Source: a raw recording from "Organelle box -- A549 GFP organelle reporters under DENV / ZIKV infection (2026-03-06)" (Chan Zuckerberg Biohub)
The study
Live A549 human lung adenocarcinoma cells, each well carrying one GFP-tagged organelle marker, were imaged in 3D every 6 h on a spinning-disk confocal in two uninfected wells, a Dengue-virus well and a Zika-virus well. Filming began a few hours after virus was added to the infected wells; no dose is given.

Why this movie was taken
It is one of 16 uninfected control fields for this marker (wells A2 and B2; this one is B2), for comparison with 9 Dengue and 9 Zika fields. It was not chosen for any event. Left: GFP-tagged TOMM70, marking the mitochondrial outer membrane, as a maximum projection that may not span the full cell depth (gamma 0.7, fixed contrast; the brightest parts can saturate). Right: label-free phase, one plane, reconstructed from brightfield. Scale 0.353 µm per pixel. Only 4 frames: 0, 6, 12 and 18 h after the first frame, so cells can move, divide or detach unseen between frames. No correction for bleaching, drift or focus was added. Fields of one well may overlap and are not independent replicates.

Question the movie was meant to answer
Without virus, what do the mitochondrial marker's distribution and brightness, and the cells' number, shape and position, look like over 18 h, and does anything change?

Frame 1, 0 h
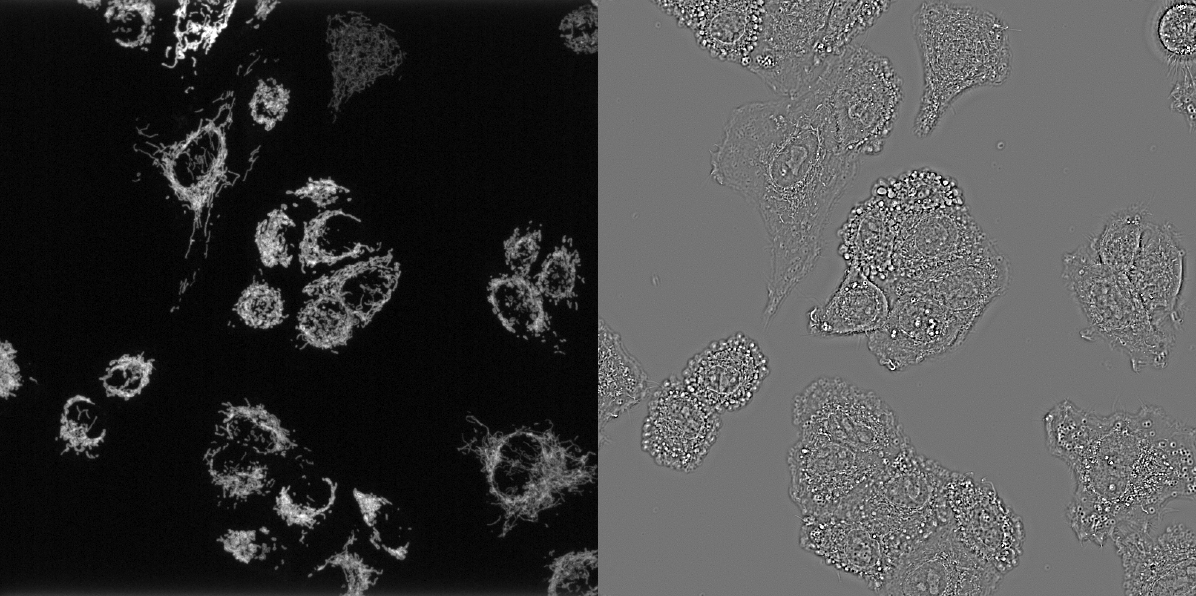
These A549 lung carcinoma cells keep their mitochondria as a tubular network gathered around the nucleus. The tubules lengthen or shorten through fusion and fission, and in other cells motors move them along microtubules. TOMM70 is an outer-membrane receptor that takes precursor proteins from Hsp70 and Hsp90 for import; in RNA-virus sensing, MAVS also associates with it, and Hsp90, TBK1 and IRF3 are then recruited [PMC7583919]. That makes it a relevant marker for a Dengue and Zika comparison. This uninfected field asks what the network and the cells do over 18 h without virus.

At the start the cells look healthy and adherent, mostly in small epithelial islands with a few singles. TOMM70 outlines threads and short rods packed into rings or crescents around dark nuclei, while the cell margins hold few mitochondria. The network follows cell shape: the large spread cell sends long, aligned tubules into its tapering tail, whereas compact cells hold dense perinuclear baskets. Beads stud the rims of many compact cells and bulge past their outline, outside the TOMM70 network, so they are probably membrane blebs; other cells hold granules within the cell body, perhaps lipid droplets or vesicles. Marker level differs between cells, with one very bright and one dim, probably reflecting expression differences. One rounded cell at the field's upper corner trails fine retraction fibres, so it has probably drawn in from a spread shape, as cells do on entering mitosis; a single frame cannot settle it.

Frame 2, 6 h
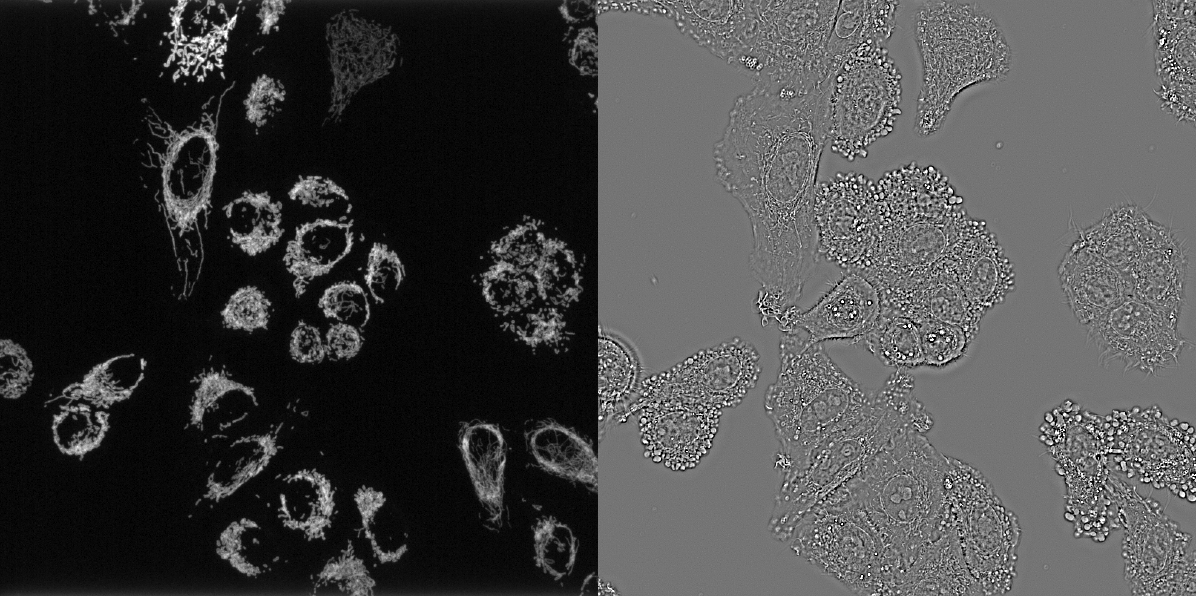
The culture is proliferating and moving, as uninfected A549 cells should, while mitochondria stay networked and perinuclear. The central island goes from about six TOMM70-labelled cells to eight: a small, closely matched pair lies where one round cell sat, each holding bright granules like those of the earlier cell, and two cells replace a larger neighbour. The compact island beside it goes from three mitochondrial baskets to four. The big spread cell at lower right has given way to two narrower ones, still joined by a thin straight strand that may be a late cytokinetic bridge. These are probably divisions completed unseen between frames, in which mitochondria were shared between daughters and the network re-formed, though migration could explain some.

That lower-right pair has also drawn in its flat margins and now bristles with beads bulging past the cell edge, probably blebs; in other cells, bleb-like protrusions store the surplus membrane left when a spread cell retracts quickly [PMC4807848]. Their mitochondria lie in tight rings inside the beaded rim, still as long fine tubules.

The rounded cell at the upper corner is replaced by spread cells with two mitochondrial masses, which favours mitosis over loose attachment. Another cell has rounded at the left edge. The tailed cell keeps its mitochondria in a tight ring, with longer threads down its tail, probably along microtubules. Brightness differences persist: the dim cell is almost unchanged, and the very bright one shows coarser tubules, possibly overexpression, though saturation exaggerates thickness.

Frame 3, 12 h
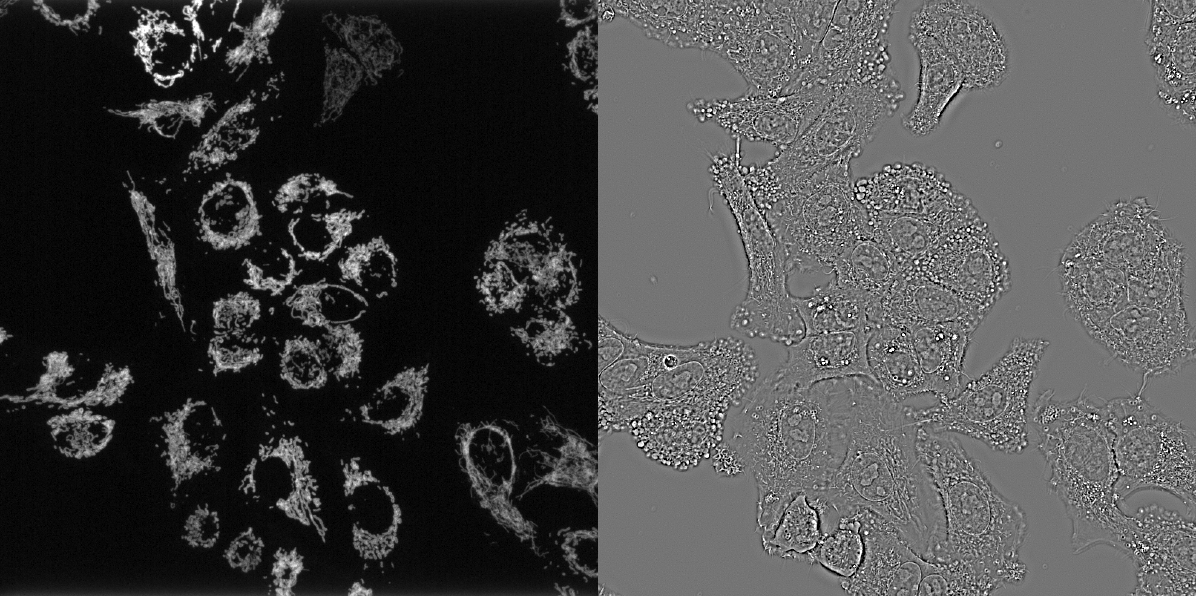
The culture keeps dividing and spreading, and in most cells the mitochondria stay tubular and perinuclear. On the left flank of the central island, one compact TOMM70 basket is replaced by two matching, facing ones, and both cells carry bright granules like those of the single cell before. At the bottom, two small, rounded cells with compact networks sit side by side, probably recent daughters that have not yet flattened. The close pair from 6 h has spread, and its networks have loosened around larger nuclear spaces, as expected when daughters re-adhere and grow.

The dim cell now appears as two adjoining, equally dim cells. Their combined TOMM70 signal is within about a tenth of the single cell's, as expected if one cell's marker was shared between two daughters. That favours a stable expression difference over a passing state.

The rounded cell at the left edge has given way to spread cells, which is consistent with mitosis. Where the tailed cell lay, there are now two slender cells, joined by a thin strand at their facing ends, and both carry fine, parallel tubules like those of the earlier cell. They are probably its two daughters, though a rearranged neighbour cannot be excluded. The beaded pair at lower right has flattened again: the bulging rim beads are gone, granules remain inside, and the tubules reach outward once more. This quick reversal fits blebs on cells re-spreading after division better than a lasting change in stored lipid.

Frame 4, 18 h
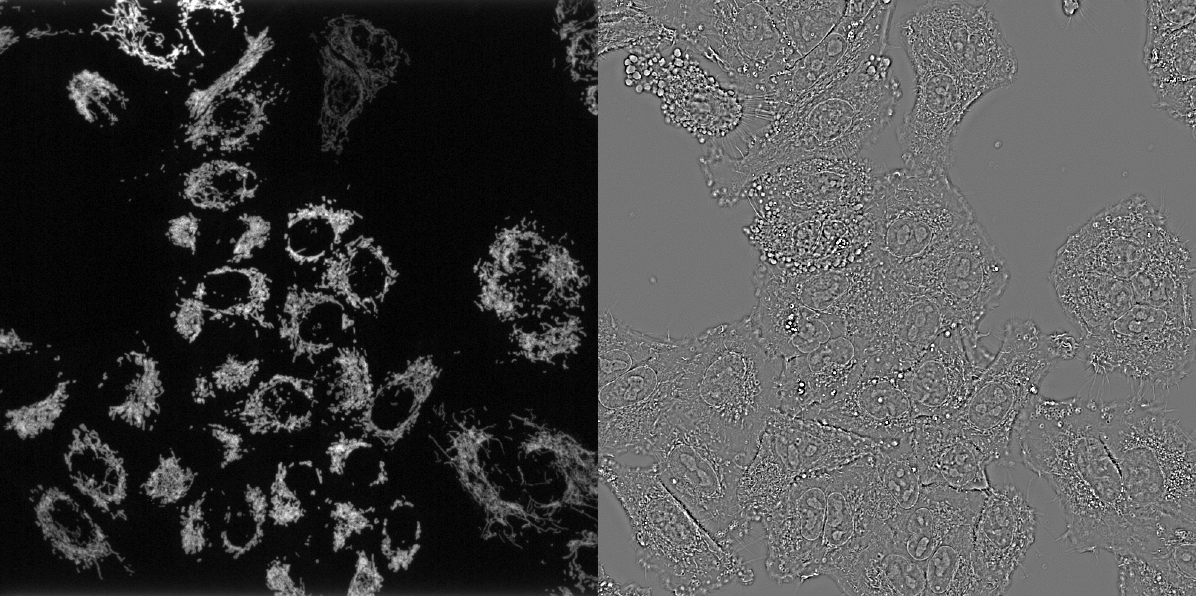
The uninfected culture is closing into a more continuous sheet as cells divide, spread and migrate; cells now cover roughly three quarters of the field, against about half at the start. The central island joins the cells below and to its left, and a bridge of cytoplasm reaches the formerly separate dim pair. Where the two rounded cells sat at the bottom, two flattened cells lie with clear nuclei side by side, which supports the earlier reading of recent daughters re-adhering. A further pair of close nuclei appears in a beaded region on the island's upper left, where one large cell lay at 12 h, so division probably continues. The narrow cell is gone from the left margin, but 6 h gaps prevent tracing it.

TOMM70 still marks tubules beside nuclei. Many networks are now one-sided, and in the likely sister pairs the nuclei meet in the middle while the mitochondria lie on the outer sides, including in the broad lower-right pair with its long tubules. In other cells mitochondria extend away from the division plane late in cytokinesis [PMC4538849], so recent division may explain this layout as well as crowding does. One cell near the top holds shorter, separate pieces, so network form varies without virus.

The dim pair stays dim. Beads remain dense on a few cells, including a contracted one at upper left that trails retraction fibres to its neighbours, while most others are flat. Over 18 h, this field shows growth and remodelling without widespread mitochondrial fragmentation, signal loss or cell loss.

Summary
A549 cells keep mitochondria in a dynamic network that fusion, fission and microtubule motors can reshape, while TOMM70 receives precursor proteins at its outer membrane. At 0 h, small islands and scattered single cells held threads and short rods mostly around their nuclei; long tubules followed the tails of spread cells. By 6 h, closely matched pairs had replaced single cells in the central island, and the broad lower-right cell had become two narrow, beaded cells joined by a thin strand, probably after divisions that partitioned the mitochondria. At 12 h, further pairs appeared: two small, compact cells at the bottom, two equally dim cells in place of one, and two slender, strand-linked cells where the tailed cell had been; the lower-right pair had flattened again. By 18 h, islands had joined into a more continuous sheet. In likely sister pairs, nuclei met in the middle and mitochondria lay on the outer sides. The network therefore persisted through apparent growth, division and spreading, though fusion, fission and transport themselves were not resolved.

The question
Partly answered. All four frames show TOMM70 in mostly perinuclear networks, without widespread fragmentation or signal loss, though a few cells hold short, separate pieces. Its layout changes with cell shape and probably with division. Brightness per mitochondrial area is nearly steady: the field median rises by about a tenth, and away from the very bright and dim cells at the top the mean changes by about 1%. Saturation, projection and lack of correction limit this. Total signal rises by about 40%, matching the growth in labelled area. Labelled cells rise from roughly 27 to about 44, an approximate count that mixes division with migration, and covered area grows from about half to three quarters of the field. No widespread death is evident, but single losses could be missed. One field cannot establish the control range or any viral effect.

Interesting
1. The compact right-hand island has three fairly separate mitochondrial baskets at 0 h, four masses at 6 h, and then four nuclei clustered within a largely shared mitochondrial rim. One division is likely; the shared rim could be tight packing, incomplete cytokinesis or cell fusion. Confidence in the arrangement is moderate, in multinucleation low. Membrane and DNA labels with imaging every few minutes would distinguish these.

2. Beaded cell rims come and go without virus: the lower-right cell is flat at 0 h, its two likely daughters are strongly beaded at 6 h, and they are flat again at 12 h. Beads bulge past the edge and lack TOMM70, so they are probably blebs. In other cells, bleb-like protrusions store surplus membrane after rapid retraction [PMC4807848]. Confidence in the change is high, in its cause moderate. Membrane and lipid-droplet dyes, plus myosin inhibition, would test this.

3. The dim cell's apparent daughters remain dim through 18 h, their combined signal staying within about a tenth of the single cell's, suggesting heritable marker expression. Confidence is moderate, as only one lineage is in full view. Lineage tracking with unsaturated GFP and endogenous TOMM70 staining would separate transgene expression from mitochondrial content.

